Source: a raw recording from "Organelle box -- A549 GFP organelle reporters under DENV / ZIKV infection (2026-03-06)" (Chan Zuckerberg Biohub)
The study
Live A549 human lung adenocarcinoma cells, each well carrying one of six GFP-tagged organelle markers, were imaged in 3D every 6 h on a spinning-disk confocal, either uninfected (two replicate wells) or infected with Dengue or Zika virus. The collection lets each organelle be compared across these conditions.

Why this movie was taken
It is one field of an uninfected control well (B6), one of 17 uninfected fields with this marker (wells A6 and B6), to set beside 9 Dengue and 8 Zika fields. No virus was added here. Left: GFP-tagged PEX3, a peroxisome marker, as a maximum projection that may not span the cells' whole depth; it is reduced in size and shown at gamma 0.7 with fixed contrast, and the brightest parts can saturate. Right: label-free phase of the same field, one plane, computed from brightfield. 0.353 µm per pixel. Only 4 frames, at 0, 6, 12 and 18 h after the first frame; cells can move, divide or detach unseen between them. Bleaching, drift and focus are not corrected. The field was not chosen for what it shows and may be uneventful.

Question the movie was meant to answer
Without infection, how are PEX3-marked peroxisomes distributed in the cells, and do their pattern and brightness, or the cells' number, shape and position, change over 18 h?

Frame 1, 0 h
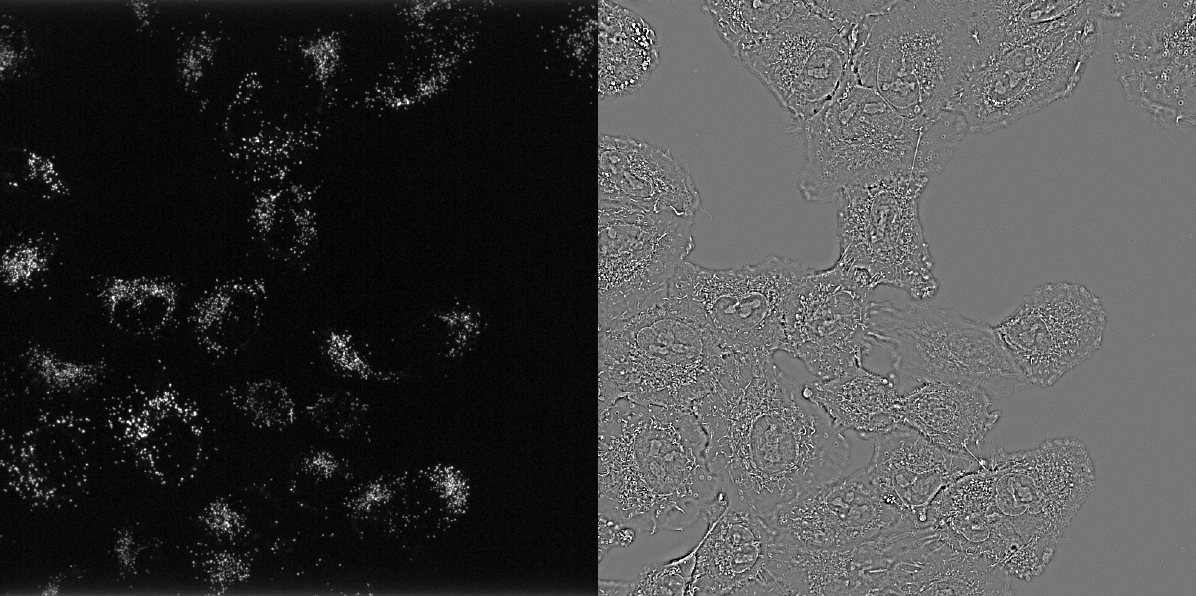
These A549 cells, an epithelial line from lung adenocarcinoma, keep many separate peroxisomes, which oxidise very-long-chain fatty acids, break down hydrogen peroxide and help make ether lipids. PEX3 sits in the peroxisomal membrane, where it docks PEX19 carrying newly made membrane proteins, so PEX3-GFP reports where peroxisomal membrane is, not how active the enzymes are. In mammalian cells generally, peroxisomes grow and divide, and kinesin and dynein move them along microtubules (PMC5888202). No virus is present here, so this well shows how much the pattern changes by itself over 18 h.

At the start the cells are spread and attached, joined in a loose sheet with open substrate still to grow into. No cell is rounded up, but two small, phase-dense cells in the lower sheet are joined by a pinched neck, probably daughters finishing a division; their puncta are fine and dim, spread around each cell body.

Elsewhere peroxisomes are discrete puncta that leave the nucleus largely clear, often massed on one side of it, probably near the microtubule-organising centre, with fewer in the outer cytoplasm. A faint rim around some nuclei may be a small PEX3 pool in the nuclear envelope and ER. Neighbours differ widely: some have bright, coarse puncta, others dim, fine ones, suggesting uneven tag expression or peroxisome content, though cell depth could contribute.

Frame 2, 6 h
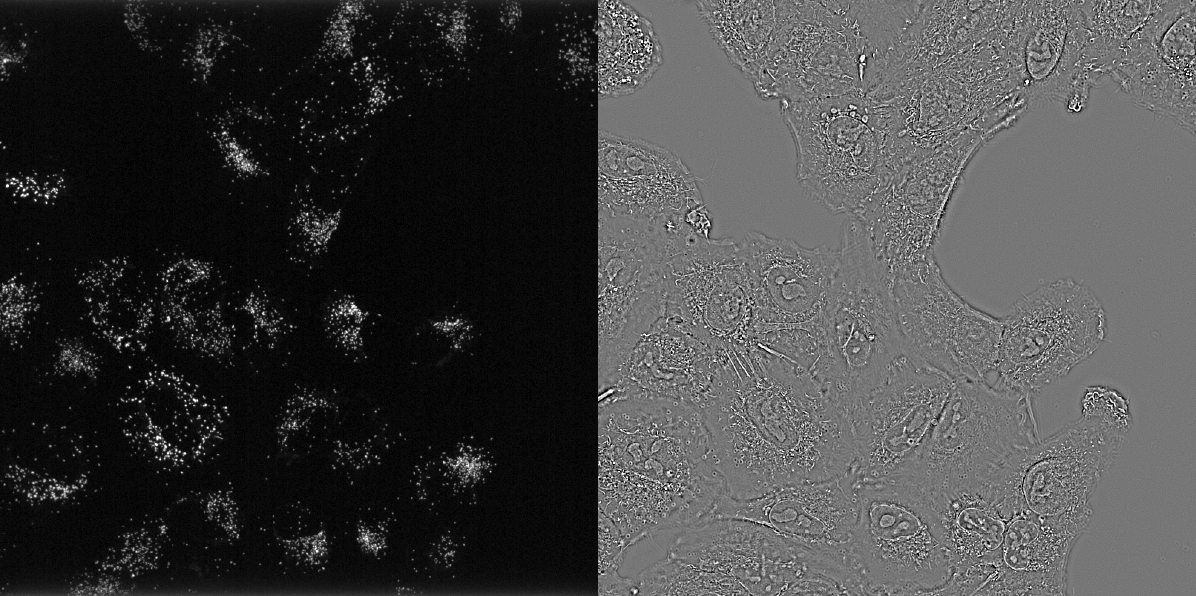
Over six hours the cells have crawled and reshaped while staying mostly attached as a sheet, and their peroxisomes have been rearranged inside them. The clearest case is the large, coarse-punctate cell in the lower sheet, apparently the same cell by its position and nucleus: its peroxisomes were massed on one side of the nucleus and now form an open, nearly even ring around it, only slightly denser on a different side. The nucleus itself has shifted by about 9 µm, broadly toward where the peroxisomes had been massed, so nuclear movement could account for much of the change; transport along microtubules probably contributed, and six-hour gaps hide the route.

A cell beside it also has puncta around its nucleus, but several other neighbours hold compact one-sided masses, so this is not a culture-wide dispersal. Puncta remain separate, and PEX3 signal per area of cell cover is unchanged, arguing against wholesale peroxisome turnover.

Where the tethered pair lay, two flat cells now sit with their nuclei side by side, as expected if daughters had respread. Cells bridging the upper and lower groups share a smooth, concave free edge, suggesting tension, probably from actomyosin. A textured knob at one cell's tip has no clear PEX3 signal and could be a ruffle or blebs. No cell is clearly mitotic, though unseen divisions are possible.

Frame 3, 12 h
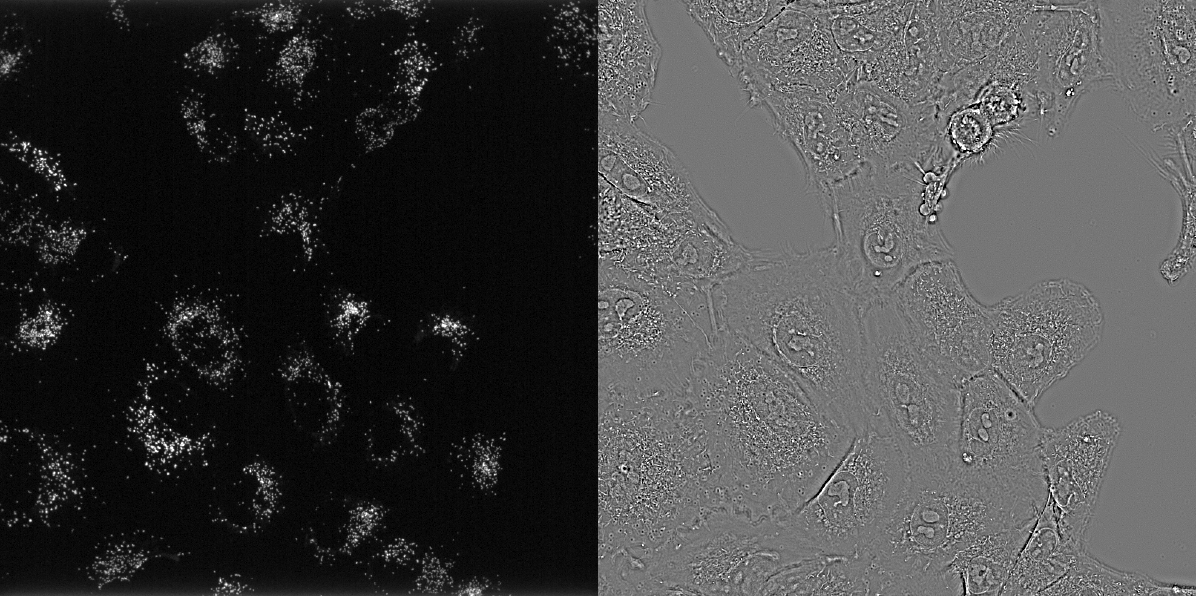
The sheet keeps remodelling, and a cell has probably just divided. Two small rounded cells, each about 14 µm across, now sit side by side at the free edge of the upper group, with fine retraction fibres still anchoring them to the substrate, as expected of daughters that have not respread. Division itself was not seen, so two cells rounding for another reason remain possible. Fine, dim PEX3 puncta lie over both, consistent with both inheriting peroxisomes. The blebbing material beside them shows little PEX3 signal and may be a retracting or dying cell part.

The large coarse-punctate cell now holds its peroxisomes in a dense crescent on the side already slightly favoured at 6 h, so the ring was a passing arrangement. Its nucleus has moved several micrometres further away from that side, so nuclear displacement is a real alternative to transport along microtubules. An adjacent, broadly spread cell has a looser ring, while two near the right edge keep compact clusters. One of these, the cell at the right-hand free edge, has gained about 60% in PEX3 signal since 6 h, although the field as a whole has not brightened per area of cell cover; more peroxisomal PEX3, or more of the cell lying within the imaged depth, could explain it. The earlier textured knob is gone, favouring a transient protrusion.

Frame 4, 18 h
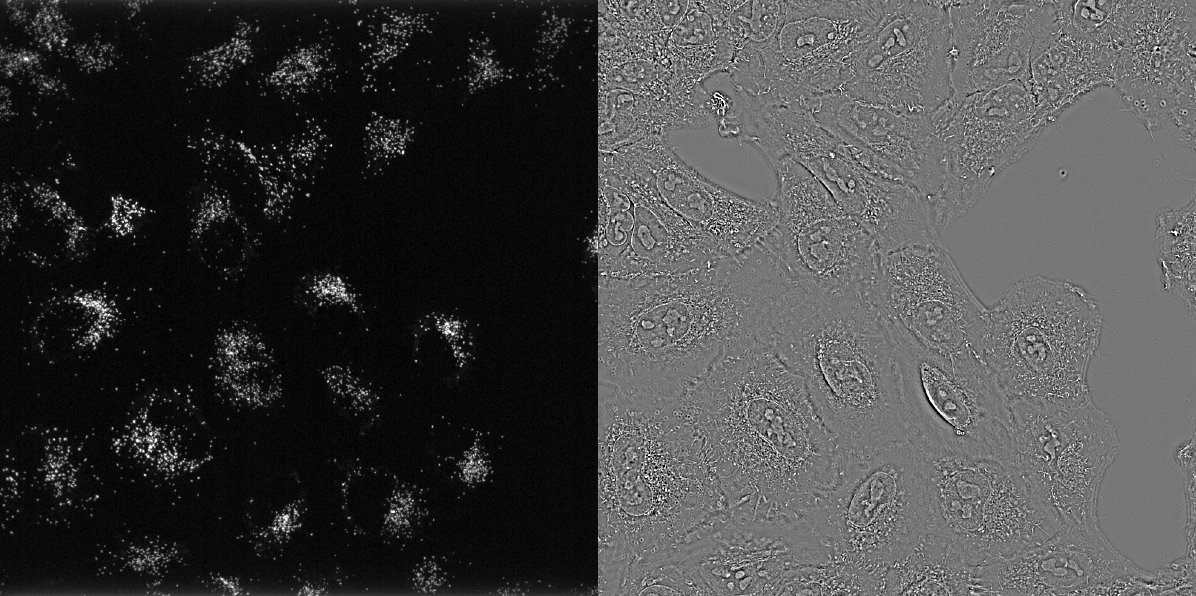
The sheet is healing over its own gaps. Cells have advanced into the open substrate between the upper and left groups, closing about 85% of what was open at 12 h and leaving only a small hole with a blebbing remnant, perhaps a dying cell or debris, at its margin; the larger right-hand gap has shrunk by about 15%. The rounded pair is gone and flat cells occupy that free edge, supporting division followed by respreading, though detachment is not excluded.

The large coarse-punctate cell keeps its crescent on the same side of the nucleus, with sparse puncta around the rest. Its neighbour with the looser ring, apparently the same cell, now has a denser cloud of puncta overlapping the nucleus in projection. A nearby lens-shaped body, about 30 by 12 µm, holds nucleoli and lies within smooth, thin cytoplasm, so it is probably the nucleus and thick perinuclear region of a flat cell, with puncta over one flank, rather than a contracted cell. Nucleoli remain visible in both, so neither is clearly mitotic.

The cell at the right-hand free edge now carries more than twice its 0 h PEX3 signal, while the field's signal per area of cell cover has barely changed. Over 18 h, peroxisomes stay discrete. Repositioning and large cell-to-cell differences therefore occur without virus, and either alone would be weak evidence of a viral effect.

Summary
Peroxisomes are separate organelles that handle very-long-chain fatty acids and hydrogen peroxide. PEX3-GFP marks their membrane, so the movie shows where they are, not how active they are. At 0 h, attached A549 cells form a loose sheet, and their puncta often mass beside the nucleus. By 6 h, the large coarse-punctate cell has a nearly even ring of peroxisomes, while several neighbours keep compact clusters. By 12 h that ring has become a crescent, still present at 18 h. Its nucleus shifts by about 9 µm in the first interval and further in the second, so nuclear movement as well as microtubule transport could produce these patterns.

The sheet remodels as this happens. A tethered pair at 0 h and two rounded cells at 12 h are probably new daughters, both with fine, dim PEX3 puncta; flat cells later occupy each place. Cells cover about 69% of the field at 0 h and 85% at 18 h. The gap between the upper and left groups is nearly closed by 18 h; the right-hand gap persists but has lost about 40% of its visible area.

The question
The movie answers this partly. In all four frames, uninfected cells hold discrete PEX3 puncta that are mostly perinuclear, as clusters, crescents, rings or looser clouds, with fewer towards the edge. Individual patterns change, most clearly at 6 and 12 h, without a shared shift towards dispersal or clustering. Total PEX3 signal rises by about 28%, nearly in step with cell cover, so signal per covered area stays within about 4%; in three other uninfected fields it rises by about 8 to 17%. Bleaching and focus are uncorrected, so small changes remain uncertain. Single cells can differ: one at the right-hand free edge more than doubles its signal. Two divisions are likely (one just before or at 0 h, one by 12 h). Nuclei counted by eye, including those cut by the field edge, rise from about 27 to about 36, through division, inward movement or both. One field with six-hour gaps cannot establish rates or typical behaviour.

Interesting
1. The coarse-punctate cell stays coarse through every rearrangement: its typical punctum is about 1.5 to 1.7 times as bright as those elsewhere at every time point. Its peroxisome size or PEX3-GFP level may be a lasting cell state, distinct from position. Confidence is moderate, since identity rests on place and nucleus. Test: track cells through division and co-stain PMP70, catalase and endogenous PEX3.

2. The cell at the right-hand free edge hardly moves and its peroxisomes stay mainly on the same side of its nucleus, yet its PEX3 signal more than doubles, nearly all after 6 h. A stable centrosome could hold the peroxisomes there, and growth of the peroxisome pool or of tag expression could brighten them; a change in how much of the cell lies within the projection is the main alternative. The rise is clear, the cause a guess. Test: image full-depth stacks with centrosomes and microtubules every few minutes, with and without nocodazole.

3. Both gaps lose about 30% of their visible area by 12 h; then the one between the upper and left groups closes by a further 85% and the right-hand one by only 15%. Epithelia generally crawl at convex edges and use actomyosin purse strings at concave ones (PMC12527913), but gap size, neighbours and the field edge, which cuts both gaps, could explain the late difference. Confidence is low. Test: image F-actin and myosin, then inhibit Arp2/3 or myosin II.

